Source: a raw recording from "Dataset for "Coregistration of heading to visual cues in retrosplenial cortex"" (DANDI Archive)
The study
The authors image calcium activity in mouse posterior dysgranular retrosplenial cortex, in local excitatory neurons or in incoming axons, to ask how this cortex aligns the sense of heading with visual landmarks.

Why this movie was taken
It is one of many recordings in which heading relative to the wall changes; nobody chose it for what it shows, so it may be uneventful. An awake, head-fixed female mouse (SKKS091; TITL-GCaMP6s, Slc17a7-Cre) is under a two-photon microscope (920 nm). A motor turns the chamber, wall and floor, around her; the wall has one black cue on a noise pattern. This is the first rotation block, lit according to the protocol. Excitatory neurons express GCaMP6s, brighter when calcium rises with firing. There is one greyscale fluorescence panel, 1.36 µm per pixel (about 650 µm across), with 150 frames 0.4 s apart, 0 to 59.6 s, timed at 10 frames/s as in the paper (the file states about 20). Full turns are completed at 7.6, 15.2, 23.0, 30.6, 38.2, 46.0 and 53.5 s; cue position is not recorded. Each frame averages 4 raw frames, cropped, reduced and lightly smoothed, with fixed contrast. Sideways motion is corrected; focus shifts and bleaching are not. The picture may be rotated or mirrored.

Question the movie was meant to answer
Does the activity of individual retrosplenial neurons relate to heading relative to the chamber as it turns, and if so, how?

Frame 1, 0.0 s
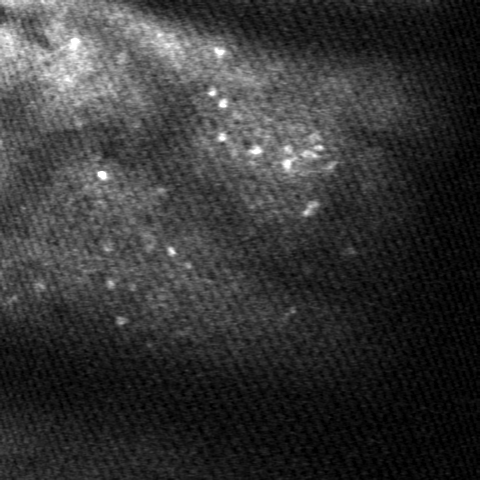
Retrosplenial cortex lies along the midline and receives head-direction input from the anterior thalamus, visual input from visual cortex, and spatial input from the hippocampal formation. Other work places some of its neurons in a heading code, each firing most around a preferred direction, and visual landmarks can anchor that code. Here the mouse's head stays fixed while wall and floor turn around her, so her vestibular organs should report no head turn. A neuron that follows heading relative to the chamber should therefore be driven mainly by the cue and wall pattern, perhaps with touch from the moving floor, and should fire at the same phase of each turn of roughly 7.6 s.

At the start, about a dozen or more excitatory neurons stand out as compact spots, many about 10–15 µm across and so soma-sized, including a cluster whose elongated members may be partly dendrites. Around them, neuropil gives a diffuse GCaMP6s haze, while broad dark areas probably reflect overlying vessels or uneven optical access, not silent cortex. The bright cells may be firing or have fired in the last second or so, since GCaMP6s decays slowly, but high resting fluorescence or indicator overload would look the same. One frame cannot separate these, nor reveal heading tuning.

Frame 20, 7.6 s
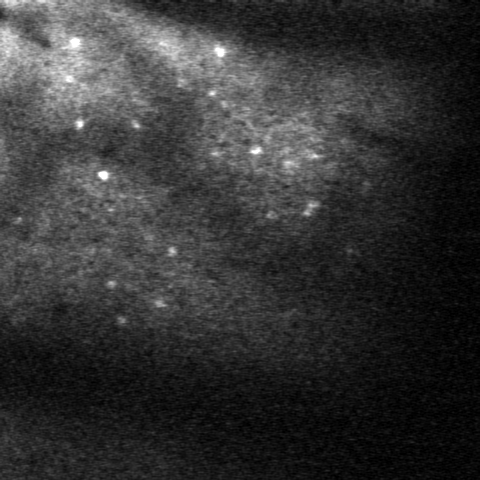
Over the first full turn, excitatory neurons change calcium individually rather than as one population, probably because each receives a different mix of inputs. One cell above the cluster fades within about 4 s, compatible with slow GCaMP6s decay after firing stops. Its brighter neighbour stays lit past 5 s, then falls almost to background. Two cells on the opposite side of the dark band brighten by about 1.6 s, dip near 4 s and recover, while another appears by 6.4 s.

The chamber is now back at its starting orientation, which makes a first test of heading. The cell beside the cluster dims near 4 s and is bright again, as heading tuning would predict, but one cycle cannot establish it. Several others, including much of the cluster, are dimmer than at 0 s, so heading alone does not set their fluorescence; startup responses, arousal or spontaneous firing could contribute. A few cells stay bright at every heading of this turn, among them one on the upper edge of the labelled tissue, from sustained firing or high baseline. Opposite changes argue against uniform dimming, though a focus shift could still contribute.

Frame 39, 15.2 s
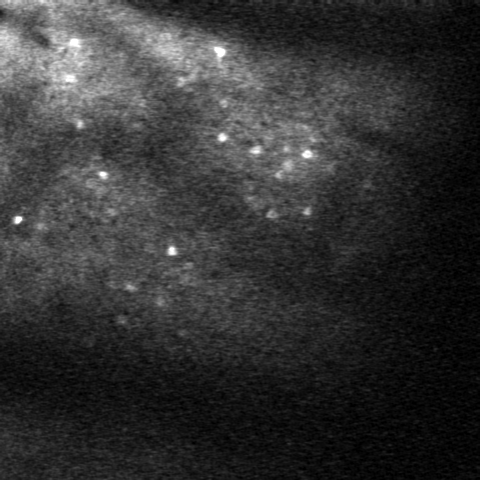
The excitatory neurons become active in staggered order during the second turn, the pattern expected if cells prefer different headings, though spontaneous firing would also look staggered. At 8.8 s several cells in the cluster are bright together, and most dim by 10.0 s; the neuropil rises by about 7% at 8.8–9.2 s, so a shared input or small focus shift probably contributes. One cell at the cluster's edge brightens by 10.0 s and stays lit to 15.2 s, long enough to suggest continued firing rather than the decay of one burst. Another, inside the cluster, is bright from 10.8 s onward.

The neuron along the upper edge of the labelled tissue is the clearest test. It is bright at 7.6 s, falls to about half from 10.0 to 11.2 s, and is bright again from about 13 s to 15.2 s, which alone would suit heading tuning. It showed no such dip at the same phase of the first turn, however, so heading by itself does not explain it. Also against a purely heading-driven response, two cells across the dark band flare between 14.0 and 15.2 s but were weaker at 7.6 s, at the same orientation. Slight focus drift could contribute.

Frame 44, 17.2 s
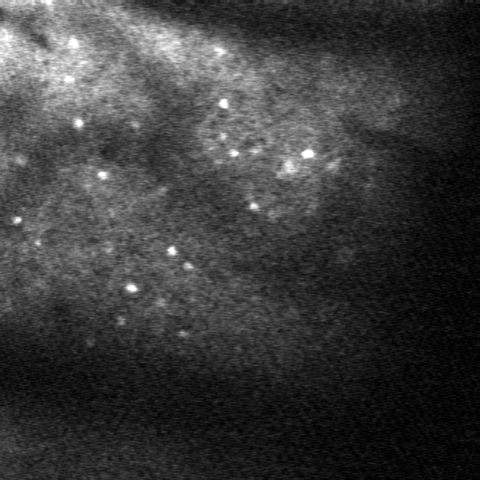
The active set of excitatory neurons changes over about the first quarter of the third turn, with activity appearing to pass between cells as expected if they prefer different headings. Above the cluster, one cell brightens gradually from 15.2 to 17.2 s, suggesting continued firing that builds up GCaMP6s signal, while the cell just below it fades steadily to about half by 17.2 s. Two more cells near the cluster emerge by 16.8–17.2 s, and one across the dark band brightens strongly from 16.4 s. The neuropil brightens by about 10% over the last second, so a shared input or focus shift probably adds to these late appearances.

The upper-edge neuron dims by 17.2 s although the haze beside it brightens, which argues against general dimming. It was also faint at 10.0 s, at a similar phase, but bright at that phase of the first turn, so heading tuning is only partly supported. Its abrupt fall may partly reflect display saturation hiding an earlier decline, or a small focus shift. Most of the cluster is weak at 16.4 s, although several members were bright at the matching phase, 8.8 s, so not all activity follows heading.

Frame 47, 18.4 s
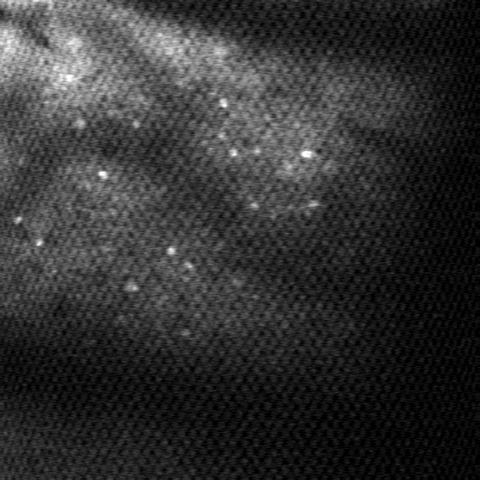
Little of this dimming can safely be read as neurons falling silent together. From 17.2 to 18.4 s many excitatory cells fade and the neuropil drops by about a tenth, which mainly returns it to its level before the rise that peaked at 17.2 s. A regular mesh texture also appears by 18.0 s and is probably interference. A passing shared input or a focus shift would both fit, and one frame series cannot separate them.

Changes against this trend are better evidence of individual firing. Across the dark band, one neuron brightens sharply by 17.6 s and remains visible at 18.4 s, while a larger neighbour loses about half its signal in 1.2 s, a pace GCaMP6s can follow when firing stops (half-decay 0.4–0.65 s in Thy1-GCaMP6s mice, PMC4177405). Below the cluster, a cell emerges as another nearby fades, and a thin process reaches toward it by 18.4 s. This could be a dendrite filling with calcium or one brought into the focal plane by tissue movement. Neither establishes heading tuning, so later turns must show a repeat at this phase.

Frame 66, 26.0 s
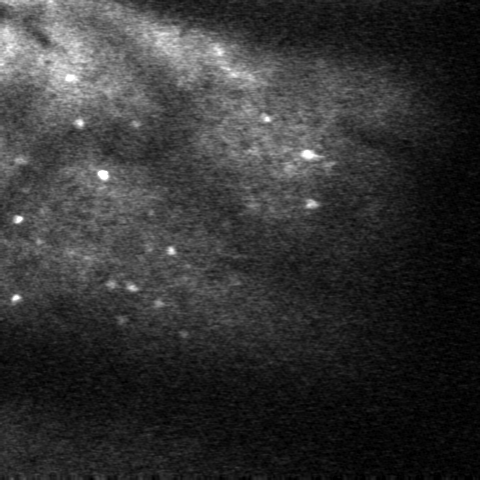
Retrosplenial neurons now give a better heading test, because 26.0 s falls at nearly the same phase of the fourth turn as 18.4 s did of the third. The bright cluster cell is lit at both: it fades by 20.0 s, recovers from about 23.2 s and is bright again from 24.8 s. A cell below it dims and recovers on similar timing. This would fit input linked to the returning cue, but before fading the bright cell had stayed lit from about 10.4 to 19.6 s, more than one full turn and so every heading. Shared focus movement could also produce the joint recovery.

Other neurons break the match. One above the cluster flares again at 20.0 s but is lost by 26.0 s; another within it peaks near 20 s and fades over about 4 s. A new cell nearby emerges by 24.8 s. The upper-edge candidate weakens further: it is brightest at 21.2–22.0 s, modest around the turn's completion and only moderate at 24.8 s.

The mesh clears by 19.6 s and returns at 23.2–23.6 s, out of step with rotation, supporting interference. The thin process also disappears by 19.6 s, so its origin remains uncertain.

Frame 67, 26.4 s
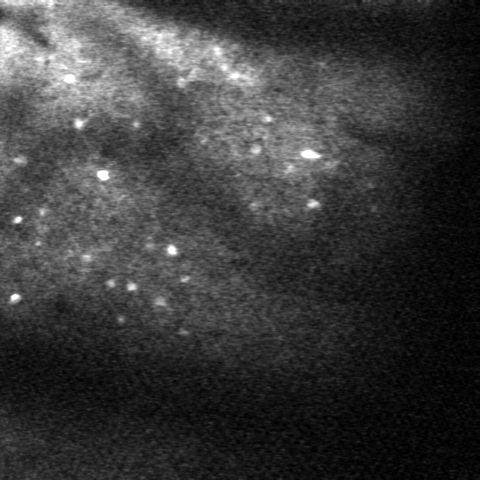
Many excitatory neurons and the surrounding neuropil brighten together within 0.4 s, on both sides of the dark band, by about 14% across the field. GCaMP6s can rise this fast during a burst, so a brief shared input, such as an arousal or movement signal, is possible. A small axial movement of the tissue is at least as likely: faint cells emerge together in the cluster, near the labelled tissue's upper edge and across the dark band, and several bright somata change outline. A short process, probably a proximal dendrite, also becomes visible on one soma across the band.

The better evidence for separate activity is a cell just above the cluster, which dims while most others gain signal, though it too could be leaving the focal plane. The bright cluster cell and the one below it stay lit, so their candidacy is unchanged. A smaller shared rise peaked 2.0 s into the previous turn, at 17.2 s, whereas this one comes 3.4 s into its turn, when the field had been dimming before. Such rises are therefore not fixed to one heading.

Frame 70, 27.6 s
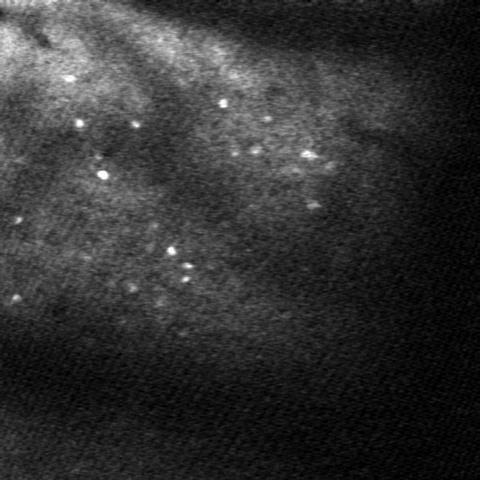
Several excitatory neurons probably begin firing while tissue movement alters which others lie in focus. The shared brightening persists at 26.8 s, when the brain has shifted sideways by several micrometres, and subsides by 27.6 s. Above the cluster, a cell barely visible at 26.4 s appears by 26.8 s, is bright by 27.2 s and stays lit after the shift has largely reversed and the neuropil has dimmed, a rise that fits a burst reported by GCaMP6s. Across the dark band, two adjacent cells also brighten and hold to 27.6 s, though focus could still contribute.

The cell below the cluster loses over 80% of its signal at 26.8 s and partly returns by 27.2 s. GCaMP6s normally decays too slowly for such a loss, so movement out of focus is likelier. Another cell across the band flashes only at 26.8 s. These changes favour movement as part of the 26.4 s rise, and weaken the lower cell's heading candidacy.

The soma above the cluster also flared at 20.0 s, 4.8 s into its turn against about 4.2 s here, a near repeat. It was lit at other phases too, including early in turns one and three, so tight tuning is unlikely.

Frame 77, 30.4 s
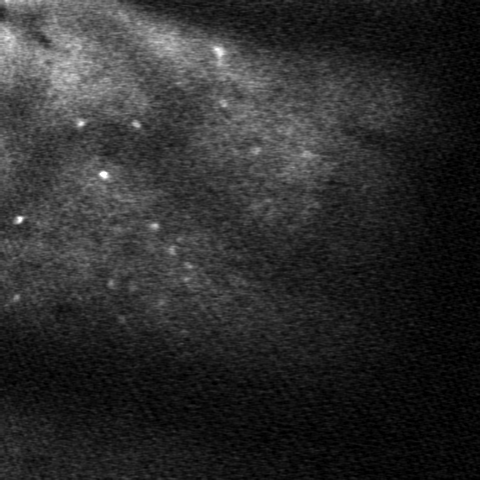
Excitatory neurons here are probably passing from one active set to another as the fourth turn ends. Most cluster cells, and the cell above them, fade over about 2 s, a pace that fits GCaMP6s clearing calcium after firing stops. Three neurons across the dark band fade too. Meanwhile another cell nearby brightens from 28.4 to 28.8 s and stays visible, a more distant one rises sharply by 30.0 s, and one stays bright throughout. These differences argue against dimming alone, though slow focus drift could still contribute.

The upper-edge candidate regains support: its soma emerges from about 28.4 s and is bright at 30.0–30.4 s, just before the turn completes, as at 7.6 and 15.2 s. A short process below it is probably a dendrite. Its modest signal near 23.0 s and earlier off-phase activity still argue against strict tuning. The bright cluster cell fades at roughly the same phase as in turn three, so cue-linked input remains plausible, but its neighbours fade alongside it.

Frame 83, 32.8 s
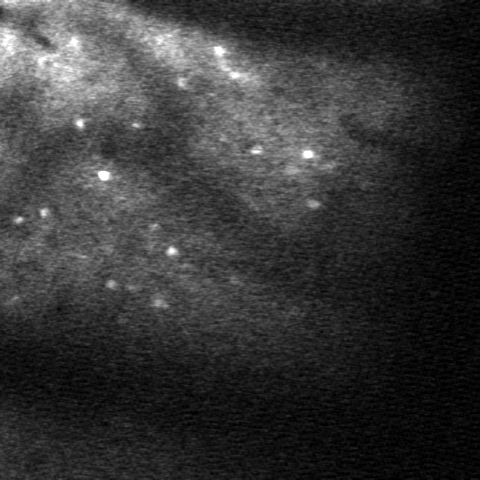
Excitatory neurons in the cluster become active again early in the fifth turn. One member is barely visible until 31.6 s, emerges by 32.0 s and is bright by 32.8 s, a rise that fits GCaMP6s reporting a burst or sustained firing. It lies where the bright cluster cell was followed earlier. It is at its brightest about 2 s after the turn's completion, as in turn four, so cue-linked input gains some support. Its onset, however, comes just over 1 s after completion here, almost at completion in turn four, and nearly 3 s after in turn two, so any link to heading is loose.

The upper-edge candidate stays bright to 32.8 s, although it was dim at similar phases of turns two and three; strict tuning is therefore less likely. A beaded extension beside it brightens from 31.6 s, perhaps a dendrite or a neighbouring cell.

Across the dark band, one neuron strengthens by 32.4 s while its neighbour fades by 32.8 s, arguing for separate activity. Focus still matters: the whole field brightens by about 15% at 32.8 s, another cluster cell flickers between frames, and a cell far across the band appears only at 32.8 s as its neighbour dims.

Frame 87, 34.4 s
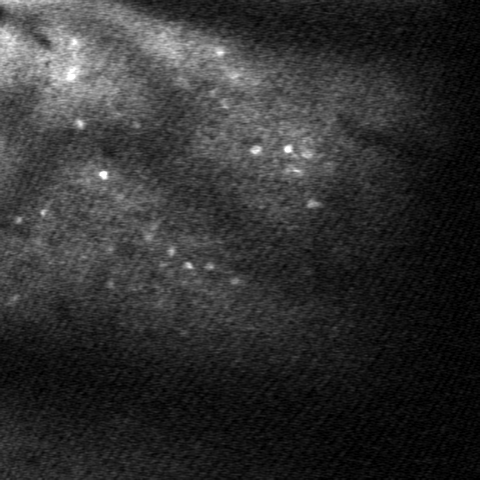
Retrosplenial neurons in the cluster appear to hand activity from one cell to another near mid-turn, while tissue movement briefly confuses the picture. At 33.2 s two cluster cells dim and a cell at its outer edge appears. By 34.0 s the first two are back and the edge cell has mostly faded, as a transient focus shift would produce; the brain also shifts sideways by several micrometres at 33.6 s. A soma with an attached process comes into view across the dark band in that frame, so movement may have revealed it.

Cells that differ between 32.8 and 34.4 s, once those two have recovered, are better evidence of firing. The brightest cluster cell falls to about half and stays there, suggesting its calcium really declined, whereas its neighbour emerges at 33.6 s and is bright by 34.0 s. Across the dark band, a bright neuron fades over about a second as two nearby cells emerge and persist.

If that brightest cell is the heading candidate, its fall comes about 2 s earlier in the turn than in turns three and four, which weakens tight tuning. Its neighbour was bright at the start of the recording and is not the cell that came on near 11 s, so its half-turn onset repeats nothing yet.

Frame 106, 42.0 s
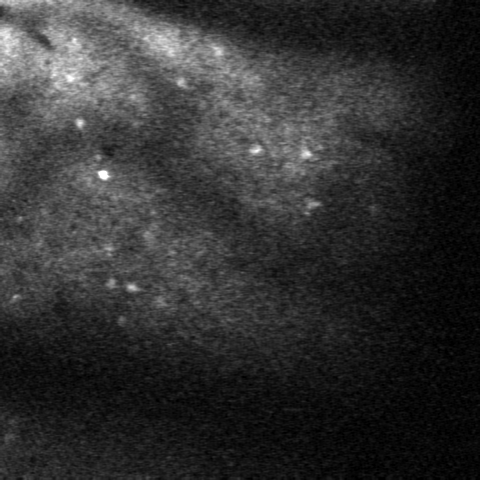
Returning to the same heading does not bring back the same set of active neurons: 34.4 and 42.0 s both fall 3.8 s into a turn, yet many excitatory cells differ. The cluster cell that was brightest at 34.4 s has dimmed by 35.6 s, shows modest signal at 38.4 s and is dark at 42.0 s, while its neighbour is now bright. A row across the dark band has also faded, with others lit nearby. That argues against tight heading tuning in these cells, though focus drift could exchange adjacent somata.

One soma beside the constantly bright cell does repeat: bright at 34.4 and 36.8 s, dim from 38.4 to 40.8 s, bright again at 42.0 s. It was lit at nearly every heading in the first two turns, however, so one repeat is weak evidence for heading. The upper-edge candidate brightens at 38.4–39.6 s, around the turn's completion, and dims by 40.8 s, regaining support for broad tuning. A cell below it rises from 38.0 s, peaks near 40 s and is still clear at 42.0 s, which suggests renewed or continued firing rather than the decay of one burst. Losses at 35.6 s coincide with the interference mesh, so they are unreliable.

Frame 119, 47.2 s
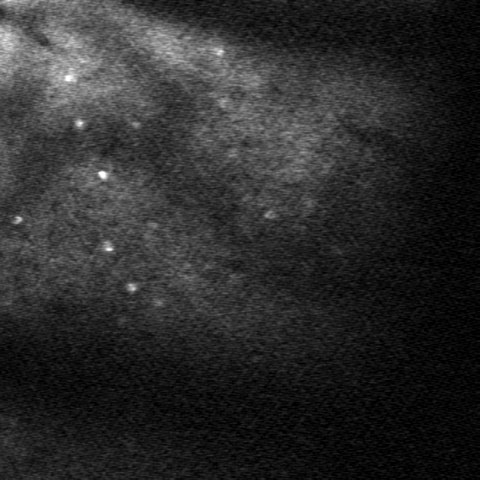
Excitatory neurons in the cluster fall quiet while cells across the dark band brighten as the sixth turn ends. The cluster's two brightest cells are lost by 43.6 s and stay dark after the mesh weakens, so interference alone cannot explain it; firing probably stopped, though focus could contribute. Across the band, a soma faint at 42.0 s brightens from 44.8 s, is bright by 45.2 s and still bright at 47.2 s, probably from sustained firing. Two neighbours peak near 45.6 s and fade by 47.2 s, as GCaMP6s would after firing slows, but the brain is displaced sideways by several micrometres at 45.6–46.0 s, so focus may exaggerate their peak.

The upper-edge candidate is bright from 43.2 to 45.6 s and dimmer by 46.4 s. It peaks earlier relative to the turn's completion than in the fourth turn, and unlike the sixth's start, so broad tuning around that heading survives, but with variable timing.

The soma next to the constantly bright cell peaks at 45.6 s and remains lit at 46.4 s, unlike at the matching phase near 38.4 s, weakening its earlier repeat.

Below the cluster, a soma visible near 44.4 s returns at 47.2 s as a ring, its dark centre probably a nucleus lacking GCaMP6s.

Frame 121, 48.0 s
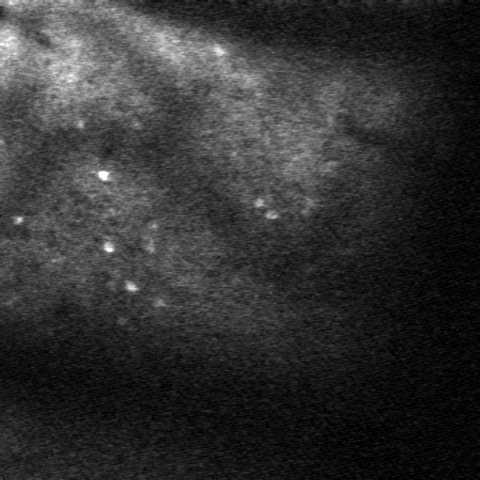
Two neighbouring excitatory neurons below the cluster probably start firing early in the seventh turn. One is not distinguishable at 47.2 s, appears faintly at 47.6 s and is clear by 48.0 s, while the ring-shaped soma beside it also gains signal; this stepwise rise fits GCaMP6s reporting new spikes. The cells could share an input, but tissue movement could also bring both into focus, and the whole field brightens by over a tenth across the same frames. The rise comes about 2 s after the turn's completion, near the early-turn recoveries seen in turns four and five, but these are different cells, and the ring-shaped one was also lit late in turns two and six.

Across the dark band, one soma fades into the neuropil by 48.0 s and another loses about a third of its signal after 47.6 s. GCaMP6s can decay at that pace when firing stops, and several nearby somata stay bright, so real calcium falls are plausible. The upper-edge candidate remains lit, as at this phase of turn five but less so in turns two and three, which favours broad or variable tuning.

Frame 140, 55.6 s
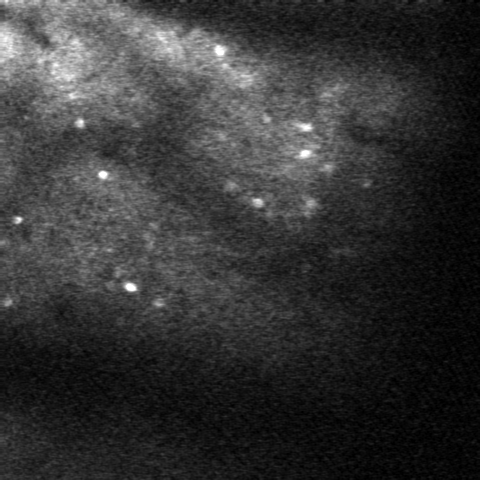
Two cluster neurons appear together early in the eighth turn, either from firing or because the tissue shifts into focus. Neither stands out through 55.2 s, but both are bright at 55.6 s, when the whole field brightens by about 12% in the same 0.4 s. The cell that is normally always bright had weakened from about 52 to 55.2 s and recovers in that frame too, which favours focus or a shared change. The timing, about 2 s after the turn's completion, is near the cluster recoveries of turns four and five, so cue-linked input remains possible. Both were dark at the matching 48.0 s, however, so any heading response is unreliable, or focus hides it on some turns.

Of the pair below the cluster, one cell weakens and is bright again one turn later, while the ring-shaped soma is nearly lost, so their shared input is doubtful.

Across the dark band, one neuron fades from 48.0 to 52.0 s, as GCaMP6s would when firing slows, and does not return with the heading. Another recovers by 52.0 s, when its neighbour also flares with a field-wide rise, and stays bright, spanning many headings. The upper-edge candidate is bright at 50.4–52.8 s, dips by about a third at 53.2–53.6 s and is bright again by 54.4 s, which leaves broad tuning around the turn's completion possible.

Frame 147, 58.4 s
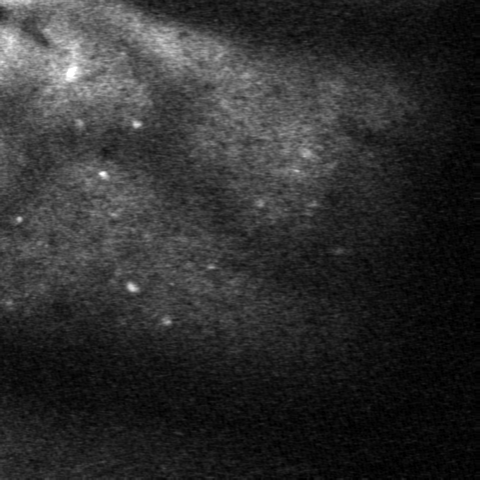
Many excitatory neurons, above all in the cluster, lose signal by mid-turn, and movement of the tissue out of focus probably explains much of it: from 56.4 s the brain sits displaced sideways by several micrometres. A cluster cell flashes only at 56.0 s, and a cell below the cluster loses over 80% by 56.4 s; both losses are too fast for GCaMP6s decay. The bright cluster cell falls more slowly, by a third at 56.4 s, so stopped firing could contribute. Two outer cells emerge as these fade, then weaken too, and even the constantly bright cell is dimmer by 58.4 s.

Across the dark band, a soma with an attached process, probably a proximal dendrite, flares at 56.8 s and stays lit to 58.4 s. It also came into view at 33.6 s, when the brain was displaced the same way, so movement may reveal it. A second, at the band's edge, builds from 56.4 s and is bright by 57.6 s, which better fits new firing.

Cluster cells faded at a similar phase in turn five, but 1–4 s later in turns four and six, so this is weak evidence for heading tuning. The upper-edge candidate was bright about 2 s into this turn, as in turns five and seven, then faded within about 1 s, so focus may distort its timing.

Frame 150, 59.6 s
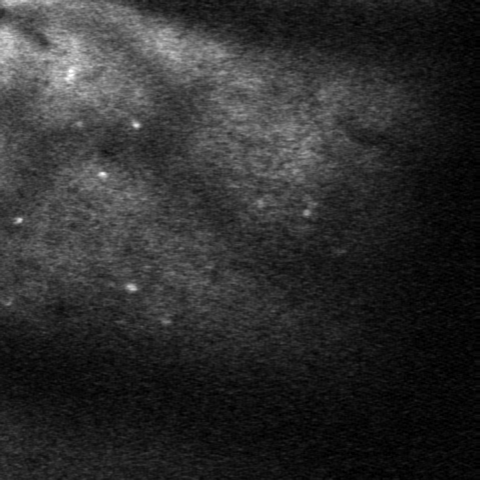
Retrosplenial neurons end the recording with the cluster nearly silent or out of focus and several cells across the dark band still bright. Two cluster somata sink into the neuropil by 58.8–59.2 s. GCaMP6s decay alone could manage that, but the whole field is then at its dimmest of the recording and the brain still sits a few micrometres off its usual position, so focus probably contributes. They stay lost at 59.6 s as the field and cells across the band recover. Below them a soma appears only at 59.6 s, too late to tell firing from movement.

The soma with the attached process dims gradually, as expected when firing slows, while the band-edge cell stays bright after a brief dip.

No distinct soma marks the upper edge now, although the candidate there was bright at the matching 52.0 s. Over nearly eight turns, individual neurons clearly vary, but when their signals are lined up by heading none repeats from turn to turn clearly beyond chance. Broad or unreliable heading tuning remains possible; testing it needs focus-controlled recordings with more turns.

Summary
Retrosplenial excitatory neurons combine head-direction, visual and spatial inputs. With the head fixed, the turning wall and cue should supply most of any heading signal. Over nearly eight turns these neurons changed calcium individually, in a shifting, staggered pattern. At 0 s the cluster was among the most active groups. Its brightest later member stayed lit from about 10.4 to 19.6 s, more than a full turn, and was bright again about 2 s into turns four, five and eight (25, 32.8 and 55.6 s), but dark at the matching 48.0 s. The upper-edge neuron was bright throughout turn one, then tended to be bright near the completion of turns and dimmer mid-turn, with timing that varied by seconds. Soma signal on the cluster's side fell by more than half over the recording, while across the dark band it changed little and one neuron stayed lit almost throughout. Rises and fades over about 0.5 s to several seconds fit GCaMP6s reporting firing and its decline. Near-total losses within 0.4 s and several field-wide rises (26.4, 32.8, 44.4, 52.0, 55.6 s) probably include movement of the tissue; the mesh is probably interference.

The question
The movie does not show that heading drives any of these neurons. They are separately active, but lined up by heading, about as many repeat from turn to turn as chance predicts (3 of 100 soma-sized spots at p < 0.05), although the same comparison found a repeating cell in another rotation recording from this mouse. The nearest to a heading response is the upper-edge neuron, on average brightest near the completion of turns and lowest mid-turn, yet that repeat is also within chance (p about 0.1). Against reliable tuning, most of the cluster was bright at 0 s but faint at 30.4 s, and active cells differed between the matched 34.4 and 42.0 s. Few tuned cells are expected: in freely moving mice about 12% of recorded retrosplenial cells met head-direction criteria (PMC10932540). Broad or unreliable tuning remains possible; focus shifts, few turns and unrecorded cue position prevent a firm answer.

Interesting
1. The active population drifts over the minute. Average soma signal on the cluster's side falls almost turn by turn, by about 60% to turn seven, while whole-field brightness falls only about 6%, so bleaching is unlikely to explain it. Adaptation to rotation, changing arousal, or a small tilt or focus drift could. Confidence in the decline is fairly high, in its cause low. Repeated blocks with a structural red label and volumetric imaging would test it.

2. One neuron across the band stays bright at nearly every heading, weakening only late (about 52 to 55 s and after 57 s), when focus is in doubt. It could fire tonically, or have high resting calcium or excess indicator. Targeted electrical recording, with a check for nuclear GCaMP6s filling, would separate these.

3. The shared rise at 26.4 s has at least four counterparts. Each brightens the field by 12–16% in 0.4 s and is followed within 0.4–1.2 s by a sideways brain shift of several micrometres. The mouse probably moved; axial motion, a real movement- or arousal-related calcium signal, or both could produce the rise. Confidence in the link to movement is moderate, in a neural signal low. Pupil and body-movement recording alongside a calcium-insensitive label would test it.

